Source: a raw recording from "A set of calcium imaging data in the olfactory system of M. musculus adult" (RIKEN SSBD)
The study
In vivo two-photon GCaMP imaging of sensory neuron cell bodies, their axon terminals in glomeruli, and mitral/tufted cells, comparing activity during nasal airflow (natural breathing, artificial sniffing or continuous flow) and during odors at several dilutions.

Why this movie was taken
It is one trial of the odor series, not chosen for what it shows. A living, tracheotomized mouse expresses GCaMP3 (brighter when calcium rises) in mitral/tufted cells; that these are dendrites in glomeruli is inferred. Guaiacol 1:1000 (inferred from the file label) is given for 12 s; onset near 55 s is inferred from other trials of the series, not recorded. Artificial sniffing has one cycle per 0.6 s (inferred). Both panels show the same 493 x 24 µm strip. Top: fluorescence in gray. Bottom: dF/F against the mean of 48-53 s, blurred by 4 µm: black no change, red +30%, yellow +80%, white +150% or more, blue -25%, cyan -50%. Frames are 0.105 s apart, each the mean of 3 scans, from 48.0 to 75.8 s of an 81 s recording. Motion and bleaching are not corrected; the detector offset is not subtracted.

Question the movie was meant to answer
Does fluorescence along the strip change with the odor or with the sniff cycle, and if so where, when and in which direction?

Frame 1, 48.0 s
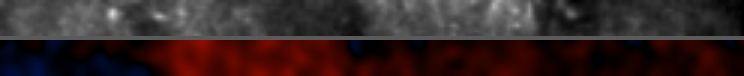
Mitral and tufted cells, the output neurons of the olfactory bulb, are filmed here through GCaMP3, which brightens as their calcium rises. The fine, mottled texture fits tangled dendritic tufts in several neighbouring glomeruli, with dimmer gaps between them, though that identification is inferred. Each glomerulus collects axons from sensory neurons sharing one receptor type. These axons excite the tufts with glutamate, while local periglomerular and short-axon cells restrain both the terminals and the tufts. Calcium enters the tufts through glutamate receptors and voltage-gated channels, so the signal mixes synaptic drive with firing. In other work, airflow alone can drive sensory neurons, partly through mechanical sensitivity (PMC8007577), so sniffing can pace the bulb without added odor. Guaiacol, expected near 55 s, will test which glomeruli it excites or suppresses and whether it alters that pacing.

The tufts are already active unevenly before odor. One continuous domain, roughly 130 µm wide and about the size of one or two glomeruli, sits about 11% above its own baseline mean, while tissue on one side is slightly below and the other side is only 3-5% raised. Such a sharply bounded domain suggests shared glomerular input, probably an airflow-driven peak, but a single frame cannot separate sniff-locked from spontaneous activity.

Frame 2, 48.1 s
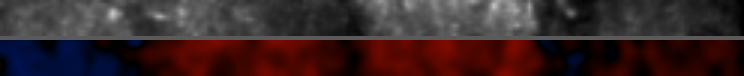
A second group of tufts is now raising its calcium as the first begins to fall, so neighbouring domains are not active in step. Across a narrow border, a domain about 120 µm wide goes from about 5% to 11% above its baseline mean in 0.1 s, and its raw fluorescence brightens too. The first domain slips from about 11% to 9%, and the flank beyond it sinks to about 5% below baseline.

If airflow drives both, they probably sit at different phases of the sniff cycle, since 0.1 s is about a sixth of it. Sensory input may reach these glomeruli at different times, or local inhibition may delay one set of tufts. GCaMP3's slow decay would keep the first domain bright after its input had ended. A slight tissue shift may add to the change, but a rise filling one domain and stopping near its borders fits shared input better. Recurrence every 0.6 s would be needed to show sniff-locking.

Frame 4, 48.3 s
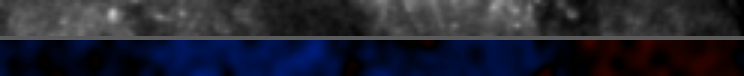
Calcium is now falling in both active tuft domains, and the first domain leads. It is back near its baseline mean by 48.2 s, while its neighbour across the narrow border is still about 6% raised. By 48.3 s both are below their means, by about 7% and 4%, and dimmer in raw fluorescence. Excitatory drive has probably paused while pumps and exchangers clear calcium. Because the baseline averages over several sniffs, a dip below it may be only the trough of a cycle and need not mean inhibition.

The tissue flanking the first domain moves the other way, from about 5% to 2% below baseline, and the weakly raised domain at the far end barely changes. This argues against uniform dimming and fits staggered phases, though tissue motion could still contribute. The first domain drops by about 16% in 0.2 s. GCaMP3's fluorescence halves in roughly 0.13 s after calcium is removed in vitro (derived from PMC4630588), so the sensor probably delays and smooths this fall, and calcium itself may drop sooner.

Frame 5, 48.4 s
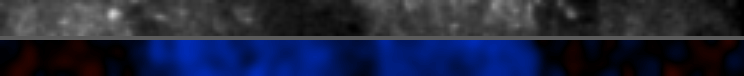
Calcium keeps falling in the two central tuft domains, which now sink together to about 12% below their means, about 0.4 s after the first one's peak. The neighbour has caught up, so the earlier lag between them has nearly closed. Input to both has probably stopped while pumps and exchangers clear calcium, though local inhibition could deepen the trough.

The far-end domain slips only from about 3% raised to its mean, too small a step in one cycle to give its tufts a timing of their own. The flank beside the first domain has crossed to about 2% above its mean, nearly opposite in phase to the centre. These differences could reflect glomeruli tuned to different parts of the sniff, but no full cycle has been seen yet.

Small bright structures in the flank stay in place and the outer border of the neighbouring domain remains sharp, which argues against a large sideways shift; movement in depth is not excluded. Weaker dimming at the border between the domains may include out-of-focus light from both.

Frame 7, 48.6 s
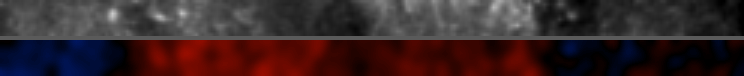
The two central tuft domains refill with calcium, about 0.6 s after the first domain's earlier peak and close to one inferred sniff. Excitatory input has probably returned with the next airflow pulse, opening glutamate receptors and voltage-gated channels. This is the first recurrence and supports sniff-locking, though one repeat cannot exclude a spontaneous rhythm.

The first domain again leads: by 48.5 s it has climbed from about 12% below its mean to baseline, while its neighbour still lags about 7% below. By 48.6 s they are about 13% and 9% raised, with brighter raw fluorescence. Repetition of this order suggests a reproducible difference in input timing or local inhibition.

The flank falls about 6% below its mean as the centre rises, repeating its opposite phase. Its tufts may be inhibited by their active neighbours or simply receive input later. The far end stays near baseline. Bright structures hold their places, but breathing-related movement in depth remains possible.

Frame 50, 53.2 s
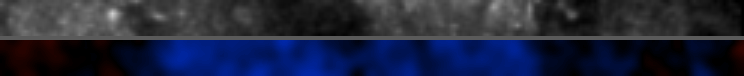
The mitral/tufted dendrites are still cycling as before, with no lasting change in calcium before the expected odor. Both central domains fall to about 13-16% below their means at 52.6 s, peak about 8-11% above at 52.8-52.9 s, and are near another trough at 53.2 s. The 52.8 s peak falls seven 0.6 s cycles after the one at 48.6 s. Such regularity makes a free-running spontaneous rhythm less likely and pacing by artificial airflow more likely, though airflow was not recorded.

The first domain again refills and empties ahead of its neighbour. Averaged over these cycles the lead is about 0.06 s, a tenth of the sniff, so this order probably reflects stable input timing or local inhibition. The flank still rises while the centre is low, by about 3% either side of its mean. The far end also cycles by a few percent, in step with the neighbour rather than after it. The tissue shifts sideways by only about 0.1 µm with each sniff, too little to produce the flank's rhythm. Movement in depth remains possible, but would have to mimic these domain-specific delays.

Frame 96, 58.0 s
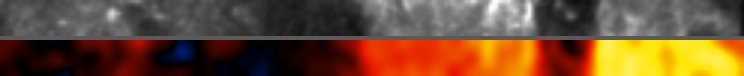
The expected odor has probably arrived, exciting three tuft domains and then releasing one of them. At 55.06 s the first domain and its neighbour jump together to about 25-30% above baseline, and the far end follows about 0.1 s later. Within a second the first domain reaches about 74%, the neighbour 90-97% and the far end about 105%, rising to 120% by 56 s. Guaiacol probably activates the receptors of all three, with glutamate release outlasting each sniff. The flank stays near baseline, so this is not general arousal, and sharp borders make tissue motion an unlikely cause.

The first domain cannot hold its response: its tufts fall to about 25% by 56.5 s and to baseline by about 57.6 s, while the far end stays about 80-110% raised and the neighbour 45-80%. Strongly driven sensory neurons may have adapted or stopped firing, or inhibition may have closed in. In other work, falls in tuft calcium usually accompany a fall in glutamate (PMC8059884), which favours lost input.

Sniff pacing persists on top: the neighbour peaks at 57.7 s and falls by 58.0 s, with the far end about 0.1 s behind. The first domain's remaining ripple now peaks in the neighbour's trough, the reverse of its earlier phase.

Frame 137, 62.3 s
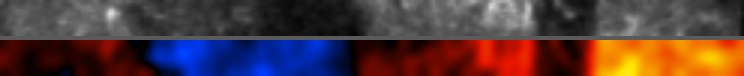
The odor response has split into fading excitation and deepening suppression. The first domain, back at baseline at 58.0 s after its brief excitation, sinks slowly to about 12% below by 60 s and 14-17% below by 62.3 s, slightly under its pre-odor troughs, and its airflow-driven peaks are gone. Only a ripple of about 1% remains, opposite in phase to the neighbour. Its tufts have probably lost phasic excitation. Sensory neurons silenced or adapted by the strong onset could cause this, as could periglomerular or short-axon cells recruited by the odor-driven glomeruli. Imaging of glutamate in other glomeruli favours loss of input for most such suppression (PMC8059884), but this signal cannot separate them. The flank stays near baseline with its weak opposite rhythm, and bright structures hold their places, so bleaching or motion is an unlikely cause.

The far end has eased to roughly 55-75% above baseline and still ripples by about 10% either way with each sniff, about 0.1 s behind the neighbour. The neighbouring domain also follows the sniff, but its peak is now about 30-50% and most of it returns nearly to baseline at 62.2 s. Sensory adaptation or growing presynaptic inhibition probably weakens the drive. Tufts bordering the gap stay higher, perhaps a separate glomerulus.

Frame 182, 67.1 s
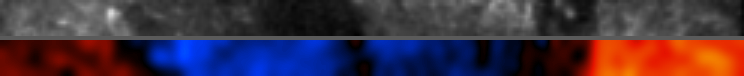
Suppression has held while much of the excitation faded. The first domain still sits about 16-18% below baseline throughout the sniff, nearly 12 s after presumed odor onset and about 9 s after its own excitation ended, with almost no airflow peak. Its input or inhibition has therefore not recovered as the neighbouring domain's response weakened.

The neighbour has lost most of its sustained odor component: its tufts fill within about 0.2 s to roughly 15-30% above baseline at 66.6-66.7 s, then fall to about 7% below it by 67.1 s, close to their pre-odor swing. Sensory adaptation or presynaptic inhibition probably removed the extra drive while sniff-paced input survived. Tufts bordering the gap still peak highest.

The far end stays about 50-65% raised until the last sniff and keeps rippling about 0.1 s behind the neighbour, so its drive is not purely continuous. The flank keeps its opposite rhythm, around a mean now about 4% raised, while the first domain is quiet, making inhibition paced by that domain unlikely. Odor should end about now. The far end's final dip to about 42% is lower than its recent troughs, but could still be part of a sniff trough.

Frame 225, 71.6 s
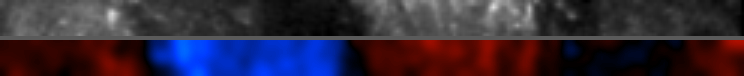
Guaiacol's presumed removal near 67 s ends the far end's excitation but briefly revives its neighbour. Far-end tufts fall from about 65% to 35% above baseline within half a second and drift to about 3% by 71.6 s, so their glutamate drive has probably stopped and pumps are clearing the accumulated calcium. Their remaining ripple is about 2% and now peaks when the neighbour is low.

As the far end falls, the neighbour's sniff peaks grow from about 20% to 37-38% at 67.9-68.5 s, and the flank rises to a mean of about 15%, peaking at 23%. The neighbour then declines over about 3 s, to swings of 16% above and 10% below baseline, while the flank stays about 10% raised. This offset response probably means that something held both back during odor: inhibition recruited by the odor-driven glomeruli, guaiacol blocking their receptors, or adaptation that eases as the concentration drops. A change in airflow when the valve closes is also possible.

The first domain does not share the revival. It deepens to about 20% below baseline with no airflow peak, so inhibition needing ongoing far-end activity cannot explain it. Slow inhibition or lasting loss of sensory input through adaptation or lingering odor fits better. Airflow pacing continues elsewhere, so its silence is selective.

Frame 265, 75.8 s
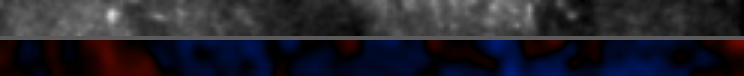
The first domain's tufts have regained their airflow-paced activity, so the suppression that outlasted guaiacol was reversible. A small peak returns near 72.5 s, and each later sniff lifts it higher, from about 13% below baseline then to 9% below at 73.2 s and 7% above at 75.6 s. By 75.4 s the trough is still about 15% below, so recovery comes mainly as the return of phasic peaks. Sniff-timed glutamate input is therefore driving them again, starting 5-6 s after presumed odor offset. Slow inhibition may have worn off, or their sensory neurons may have recovered from adaptation or lingering odor; the gradual recovery alone cannot say which. Its return also makes bleaching or a lasting focus change less likely.

The original order is back too: the first domain bottoms and peaks about 0.1 s before its neighbour, while the flank peaks around their trough. The neighbour now swings lower, from about 18% below baseline to barely above it. Its decline was under way before the first domain's peaks returned, so its own adapted input is a likelier cause than inhibition from that domain. Far-end tufts only ripple weakly near baseline.

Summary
Mitral and tufted cells read sensory input in glomerular tufts, and GCaMP3 reports their calcium. Before odor, two central domains swung about 10-15% either side of baseline every 0.60 s. The first led its neighbour by about 0.06 s and the flank ran nearly opposite at about 3%. This fits airflow pacing, with glutamate driving calcium in and pumps clearing it between sniffs. At about 55.1 s the first domain and its neighbour jumped together and the far end followed about 0.1 s later, reaching peaks of about 74%, 97% and 120%. The first domain's excitation collapsed to baseline by about 57.6 s and turned into suppression of 15-20% without airflow peaks, lasting until about 72.5 s. The neighbour's response stayed strongly sniff-paced and faded. The far end eased to about 55-70%, fell steeply near 67.0 s and was near baseline by about 70 s. Just after that fall the neighbour's peaks rebounded to 38% and the flank rose about 15%. The first domain's peaks returned stepwise from 72.5 s.

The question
Yes, fluorescence changes with both, though airflow and odor timing were not recorded. Odor: the far end rises throughout, the neighbour rises and fades, and the first domain rises for about 2.5 s and then falls below baseline; the neighbour and flank rise again after offset. The far-end step from about 55.1 to 67.0 s matches a 12 s odor. Sniff: the central domains cycle at 0.60 s, with the flank in opposite phase. Sideways motion is too small to explain this. Breathing-linked movement in depth cannot be fully excluded, though domain-specific delays and the selective loss and return of cycling argue against it. Three other guaiacol trials of this field show the same onset, biphasic first domain, phase order and flank rise; the neighbour's rebound appears clearly in two of them. All come from one field, so other animals remain untested.

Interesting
1. The first domain was excited within the first sniff, silenced within about 2.5 s, and stayed silent 5-6 s past odor offset. The sequence is secure, the cause unknown: strongly driven sensory neurons may have adapted or stopped firing, or inhibition may have persisted. Elsewhere, tuft suppression mostly accompanies reduced glutamate (PMC8059884) and survives GABA-B block (PMC8578712). Imaging sensory terminals or glutamate in this glomerulus at lower dilutions would separate input loss from inhibition.

2. As the far end switched off, the neighbour and flank rose. I am fairly sure of the event, unsure whether it is release from inhibition, release from receptor block, eased adaptation or an airflow change at the valve. A blank valve switch and recorded airflow would test the last; terminal imaging would test the others.

3. Domains kept a fixed order within the sniff, which returned after the silence. Input timing may be part of each glomerulus's identity. The lead is shorter than one frame, but it repeats over many cycles and trials. Faster imaging with recorded airflow and varied sniff rates would test it. The flank kept its opposite rhythm while the first domain was silent, so that domain is unlikely to pace it; a calcium-insensitive label would test depth movement.

